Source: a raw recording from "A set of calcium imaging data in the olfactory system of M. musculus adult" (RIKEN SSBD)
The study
Two-photon GCaMP imaging in living adult mice, at several stages from sensory neurons to mitral/tufted cells, comparing activity during nasal airflow (natural breathing, artificial sniffing or continuous flow) and during odors at several dilutions.

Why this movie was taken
It is one recording of many in that collection, not chosen for its content, and may be uneventful. Tracheotomized mouse, olfactory bulb, GCaMP3 in mitral/tufted cells (dendrites in glomeruli, inferred). Odor: guaiacol 1:1000 (inferred from the file label), for 12 s; onset near 55 s is inferred, not recorded. Artificial sniffing, one cycle per 0.6 s (inferred). Both panels show the same 445 x 24 µm strip, 0.66 µm per pixel (enlarged 3x). Top, gray: fluorescence. Bottom: dF/F against the 48-53 s mean, blurred by 4 µm: black no change, red +30%, yellow +80%, white +150% or more, blue -25%, cyan -50%. Frames are 0.107 s apart, each the mean of 3 scans, covering 48.0-75.9 s of an 81 s recording. Detector offset is not subtracted; motion and bleaching are not corrected.

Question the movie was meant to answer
Does fluorescence change along the strip during sniffing and around the odor period, and if so where, when and in which direction?

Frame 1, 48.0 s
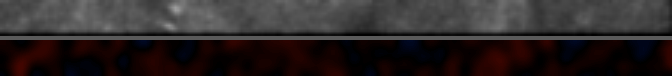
Mitral and tufted cells, the olfactory bulb's output neurons, are probably being sampled here where their apical dendrites branch inside glomeruli. Each glomerulus gathers axons from sensory neurons expressing one odorant receptor; their glutamate excites the dendritic tufts, while periglomerular and other interneurons limit or suppress the response. Calcium entering during synaptic drive and spiking brightens GCaMP3, which follows this activity with a lag of tenths of a second. Because the mouse is tracheotomized, its lungs are ventilated independently of the nose, so artificial sniffing sets nasal airflow. In other work, airflow alone can drive some sensory neurons, partly through their mechanosensitivity, so the test is how guaiacol adds to or alters sniff-paced activity. With glomeruli typically 50-100 µm wide, this strip could cross several.

The tissue is now in its pre-odor state, about 7 s before the inferred onset. Resting GCaMP3 signal is diffuse, as expected of dense neuropil, with a few brighter patches and two small bright spots that may be dendrite segments or parts of a cell; darker gaps could be vessels or glomerular borders. The dF/F shows only weak, scattered rises and dips, with no glomerulus-sized activation. One frame cannot separate sniff-locked activity from noise, and this moment belongs to its own baseline.

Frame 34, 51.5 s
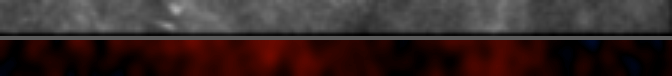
Before odor, mitral/tufted dendrites in two parts of this strip already follow a regular rhythm, probably paced by nasal airflow. GCaMP3 rises and falls about every 0.6 s, by roughly 8% either side of its mean, in the neuropil between the two bright spots and the dark gap and, in step, in the brighter patch beyond that gap. Highs recur at 48.4, 49.1, 49.7, 50.2, 50.9 and 51.5 s, with lows between them. This matches the inferred artificial sniff, so each inhalation probably delivers a small volley from receptor axons, smoothed by the indicator.

The tissue before the spots and just beyond the gap swings by only about 3%, and the tissue past the patch by less than 2%. Such patchiness would fit glomeruli that differ in sensitivity to airflow; in other work, inhaling clean air excited about a tenth of superficial tufted cells and no mitral cells tested (PMC6597857). A rigid shift of the tissue would hardly respect these borders, and the bright spots shift sideways with the cycle by only about 0.1 µm or less. Movement in depth remains possible.

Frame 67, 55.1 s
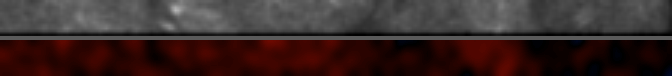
Mitral/tufted dendrites keep their airflow-paced rhythm, with no recognizable guaiacol response up to the inferred onset. GCaMP3 between the bright spots and the dark gap peaks at 52.2, 52.7, 53.4, 54.0, 54.5 and 55.1 s, never by more than about 10% on average, and dips by up to about 10% between peaks. The brighter patch beyond the gap rises and falls in step. Two separate territories sharing one phase fit a common sniff driving glomeruli of similar sensitivity, while the neuropil between them, just beyond the gap, hardly takes part.

The rise at 55.1 s is another beat of this rhythm and no larger than earlier ones, so it cannot be credited to odor. Even if the valve has just opened, guaiacol must still be drawn in, activate the receptor neurons' cAMP cascade and drive the dendrites before GCaMP3 brightens, probably taking several tenths of a second.

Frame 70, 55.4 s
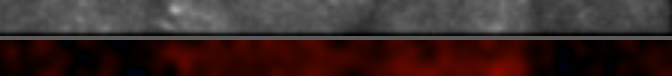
Mitral/tufted dendrites complete another sniff cycle, and the first sign of guaiacol may appear in its rise. Between the bright spots and the gap, GCaMP3 falls from about 7% at 55.1 s to -3% at 55.3 s and returns to about 7% at 55.4 s; the brighter patch swings from about 8% to -5% and back to 10%. These values and this timing repeat the airflow rhythm of the preceding seconds, which fits receptor axons exciting the dendrites in sniff-timed bursts.

What is new lies in the neuropil just beyond the dark gap. It has stayed within about 5% of its mean until now, but reaches about 9% at 55.4 s, as high as the airflow-sensitive territories beside it. That suggests a glomerulus little driven by airflow is beginning to receive odor-driven input on this inhalation.

The tissue before the bright spots and past the patch stays near baseline. A single 9% value is small, so it must grow or recur to count as an odor response.

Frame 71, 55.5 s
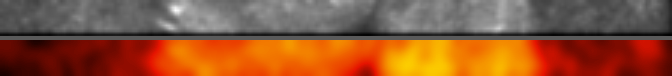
The mitral/tufted dendrites now respond strongly and together, probably to the first guaiacol-laden sniff reaching the receptor neurons. Within about 0.1 s, GCaMP3 climbs from about 7% to 50% between the bright spots and the dark gap, and from about 10% to 60-70% beyond the gap. This is several times every pre-odor swing. The rise begins where the airflow rhythm was already due to climb, so the inhalation probably sets its timing and 55.4 s was its leading edge. Such a steep rise fits a synchronous volley of glutamate from receptor axons, amplified by dendritic spiking and excitation within glomeruli.

The active tissue ends sharply at the bright spots and at the patch's far edge, and dips at the gap. Two adjacent territories, roughly 140 and 110 µm wide, are therefore probably separate glomeruli or small groups of them. Tissue outside rises by only about 10-20%, from modest drive or out-of-focus light. Movement would hardly produce these bounded territories. Whether the response persists or follows each sniff is still open.

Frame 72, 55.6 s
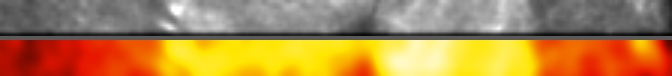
Mitral/tufted dendrites are still being driven harder, and the response now extends well beyond the two strong territories. GCaMP3 reaches roughly 70-85% between the bright spots and the dark gap. Beyond the gap it is about 80-100%, rising to about 130% in the half nearest the gap. That uneven peak could reflect two glomeruli within this territory, or tufts receiving different input. The signal has climbed for about 0.3 s, half an artificial sniff, which fits a receptor-axon burst smoothed by GCaMP3's slow rise; the spiking itself may already have peaked.

The flanking tissue has roughly doubled or tripled, from about 10-20% to 25-45%, proportionally more than the core. Out-of-focus light alone therefore explains it less well than before; weaker, slightly later drive to neighbouring glomeruli is plausible. A small focus near the far end reaches about 65-75% and brightens in raw fluorescence, probably a separately active dendrite or glomerular edge, though movement could contribute there.

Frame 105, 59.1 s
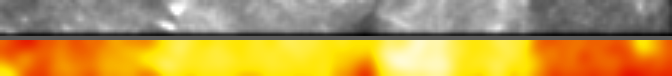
The mitral/tufted dendrites sustain their probable guaiacol response and now pulse strongly with each sniff. Between the bright spots and the gap, GCaMP3 peaks at about 95% at 55.7 s, 116% at 56.2 s and 110% at 56.8 s, falling to about 72% between pulses. The nearer half beyond the gap, about 55 µm wide, reaches roughly 190% at 56.2 and 56.9 s, beyond the display's ceiling, while its far half peaks near 127%. Keeping its edges throughout, the near half is probably a separate, more strongly driven glomerulus.

The second pulse tops the first, probably because calcium and slow indicator decay carry over between sniffs. Peaks then slip to about 95%, 150% and 105% by 59.3 s although odor should still be present. Receptor-neuron adaptation or bulbar inhibition could explain this; in other work, bulb output declined over repeated odor while receptor input stayed relatively stable (PMC8474650). Bleaching alone fits poorly, because the tissue before the spots holds its level. Its own pulses peak about 0.1-0.2 s after those of its neighbours, suggesting slower or indirect drive, and a small focus at its outer end, distinct by 56.5-56.8 s, persists.

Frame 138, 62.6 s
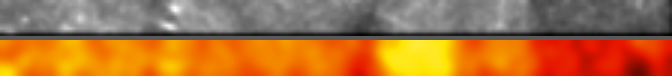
The mitral/tufted dendrites keep firing one calcium pulse per sniff while guaiacol is presumably still present, but the pulses ride on a sinking level. Between the bright spots and the gap, GCaMP3 peaks fall from about 95% at 59.2 s to 80% at 62.2 s, and troughs from about 52% to 39%. In the strongest glomerulus, peaks fall from about 153% to 133% and troughs from about 104% to 85%; its far neighbour behaves likewise. The swing of about 40-50% per sniff hardly shrinks, so phasic receptor input continues while sustained drive declines. Adaptation or growing inhibition could do this.

Tissue past the far edge declines more, its peaks dropping from about 56% to 38%. Tissue before the spots instead holds near 60%, and its troughs rise from about 50% to 60%, which argues against uniform bleaching. Its pulses still come about 0.2 s after those between the spots and the gap. Such a lag would fit a glomerulus driven later in the inhalation; mitral/tufted cells in other work differ widely in inhalation-linked latency (PMC6597857).

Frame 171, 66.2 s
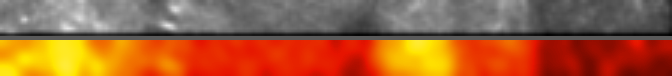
The mitral/tufted territories slowly diverge during presumed continuing odor: the main responders weaken slightly while the tissue before the bright spots strengthens. Compared sniff by sniff, GCaMP3 between the spots and the gap changes little, its peaks slipping from about 75% to 70% and its troughs from about 39% to 33%. The strongest glomerulus declines from peaks of about 127% to 118% and troughs of about 85% to 74%, and its far neighbour from about 87% to 77%. The response has thus nearly settled, with each inhalation still delivering a pulse of about 40%.

Tissue before the spots climbs from about 60% to 70-80%, mostly in its outer two thirds; the part nearest the spots does not share the gain. Late recruitment or relief from inhibition as the neighbours adapt is possible. One bright point there has gained contrast against its surroundings, whereas others hardly change, which fits a newly active dendrite or a small shift in depth better than a sideways shift of the tissue. The pulses there peak about 0.2 s after their neighbours', so it is often high just as they fall.

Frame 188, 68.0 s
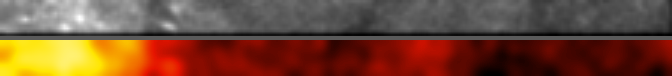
The mitral/tufted dendrites lose their guaiacol drive between one sniff and the next, near the inferred odor end at about 67 s, but not all territories lose it alike. The pulses at 66.4 and 67.0 s are full-sized, reaching about 72% between the bright spots and the gap and 110% in the strongest glomerulus. At 67.6 s the next pulse reaches only about 51% between the spots and the gap. The strongest glomerulus has no pulse and decays from about 110% at 67.0 s to 20% at 68.0 s, as expected if guaiacol was its main drive.

Its far neighbour also misses this sniff. It stays near 24%, already below its earlier troughs of about 36%, and sinks to about 6% by 68.0 s. Brief inhibition could silence it, or its receptor input could fail for one inhalation.

Tissue before the spots keeps swinging, from about 59% at 67.0 s to about 83% at 67.3 s and again near 68.0 s. Its delay of about 0.25 s makes it look opposed to its neighbours. Sideways movement with the sniff is only about 0.1 µm, so delayed drive is likelier than motion in the plane, though change in depth remains possible.

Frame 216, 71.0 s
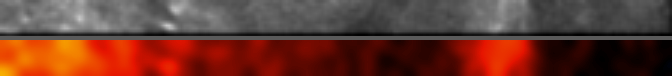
After the inferred odor end, two of the territories regain sniff-paced activity that is stronger than before odor. The far half beyond the gap, down to about 4% at 68.1 s, pulses to about 42% at 68.3 s, 56% at 69.0 s and 64% at 70.1 s, with troughs of about 16-30%. Its pre-odor swings were only about 8% either side of its mean. The guaiacol-dominant near half falls to 6-15% and barely pulses, which supports two separate glomeruli. The growth over several sniffs fits recovery from odor-evoked inhibition or receptor adaptation, after which airflow, or guaiacol left in the nose, drives the far glomerulus again.

Between the spots and the gap, pulses continue without a break, peaking at about 39-45% with troughs at 10-16%, also larger than before odor. Lingering odor is a plausible cause, since in other work small responses just after odor were attributed to incomplete clearance from the nose (PMC6597857).

Tissue before the spots relaxes from about 83% to 44%, more slowly than the indicator's own decay, so it is probably still being driven.

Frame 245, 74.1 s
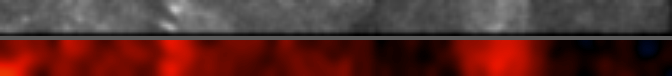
The mitral/tufted dendrites are still paced by sniff-driven input 4-7 s after the inferred odor end. Between the bright spots and the gap, GCaMP3 pulses every 0.6 s, with peaks easing from about 46% at 71.3 s to 34% at 73.7 s and troughs from about 14% to 7-10%. The far glomerulus, about 50 µm wide, pulses slightly later in the same cycles, from peaks of about 64% to 57% with troughs of about 25-30%. Its post-odor gain therefore fades only slowly, which argues for a lasting change in drive or inhibition, or slowly clearing odor, over a brief rebound.

The guaiacol-dominant glomerulus between them stays at 3-14%, suggesting much greater sensitivity to odor than to airflow.

Tissue before the spots relaxes from about 44% to 18%, carrying only small ripples of a few percent that are not in step with the neighbouring pulses. Fading recruitment fits this steady decline; slow refocusing could contribute.

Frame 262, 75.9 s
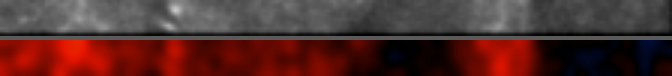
Sniff-paced drive persists in the mitral/tufted dendrites 7-9 s after the inferred odor end. GCaMP3 between the bright spots and the gap peaks at about 29-35% (74.3, 75.0 and 75.5 s) and falls to about 5% between. The far glomerulus pulses with it, from about 17-27% up to 48-56%.

Its peaks remain about five times the roughly 10% reached before odor, and its swing per sniff has about doubled, whereas the guaiacol-dominant glomerulus beside it is back within about 10% of baseline. Residual odor, reduced inhibition or altered receptor sensitivity could sustain this gain; both airflow-sensitive territories are fading slowly, as clearing odor or recovery would predict. Slow focus drift could add to the level but not to the larger pulses.

Tissue before the spots hovers at about 13-26%, highest at 75.4 s while its neighbours are low, so any remaining pulses there are small and out of step. The fast falls elsewhere, from 56% to 23% in 0.3 s, are similar in speed to the decay when odor ended, so indicator decay can explain them without movement.

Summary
Mitral/tufted dendrites, probably within glomeruli, integrate receptor-axon glutamate with local inhibition, and GCaMP3 reports the resulting calcium with a lag. From the start, two territories pulsed every 0.6 s, by about 8% either side of their mean, probably with airflow. At 55.4-55.6 s, just after inferred odor onset, the neuropil between the bright spots and the patch's far edge brightened steeply, starting on the rise of one sniff. The strongest glomerulus, just beyond the dark gap, peaked near 190% at 56.2-56.9 s and its sniff peaks declined to about 110% by 67.0 s, consistent with adaptation or inhibition. Its neighbour across the gap went from peaks of about 116% to 72%, pulsing by about 40% per sniff throughout. Tissue before the bright spots instead strengthened late, to about 83% at 68.0 s, and its pulses lagged. When odor ended, the odor-dominant glomerulus fell toward baseline, while the far glomerulus missed one sniff and then pulsed to 50-64%, as did the neuropil before the gap to about 30-45%.

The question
Yes, with limits on cause. Fluorescence follows the sniff cycle in all three periods: two territories before odor, nearly the whole strip during it, and mainly the same two territories afterwards, at roughly double their earlier amplitude. Around the odor period it increases everywhere, faint by 55.4 s and strong by 55.6 s, most just beyond the gap and less in the flanks. No sustained, glomerulus-sized decrease below baseline appears. The odor response ends between the sniffs of 67.0 and 67.6 s. Three sister guaiacol trials show the same sequence, with onset at the same sniff phase although its clock time varies by about 0.3 s. Guaiacol is therefore the likely cause, but valve and sniff times are inferred and there is no blank. Sideways movement with the sniff was only a few tenths of a micrometre at most; change in depth was not measured.

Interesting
First, the far glomerulus misses one sniff at odor end, then pulses to 48-64% through 75.9 s, against about 10% before odor. Release from inhibition, receptor recovery or residual odor could explain the gain. Confidence is high in the change, which repeats in the sister trials, and low in mechanism. Blank trials, longer recordings, an odor-clearance measurement and receptor-axon imaging would help.

Second, tissue before the spots strengthens as the main responders decline, and its pulses come about 0.2 s later than those between the spots and the gap, which can look like opposition. The lag and late rise recur in sister trials, favouring delayed drive over chance movement, though a repeatable depth shift or blood-flow change is not excluded. Confidence is moderate in the lag, low in its cause. A calcium-insensitive red marker with volumetric imaging, then local GABA-receptor block, would separate these.

Third, the odor-dominant glomerulus follows sniffs strongly during odor, by about 20% either side of its mean, but by only about 3% before and after, unlike its neighbours. Odor and airflow sensitivity therefore seem separable between adjacent glomeruli. Confidence is fairly high for this field, from four trials. Varying flow without odor, and guaiacol dilution at fixed flow, would test it.

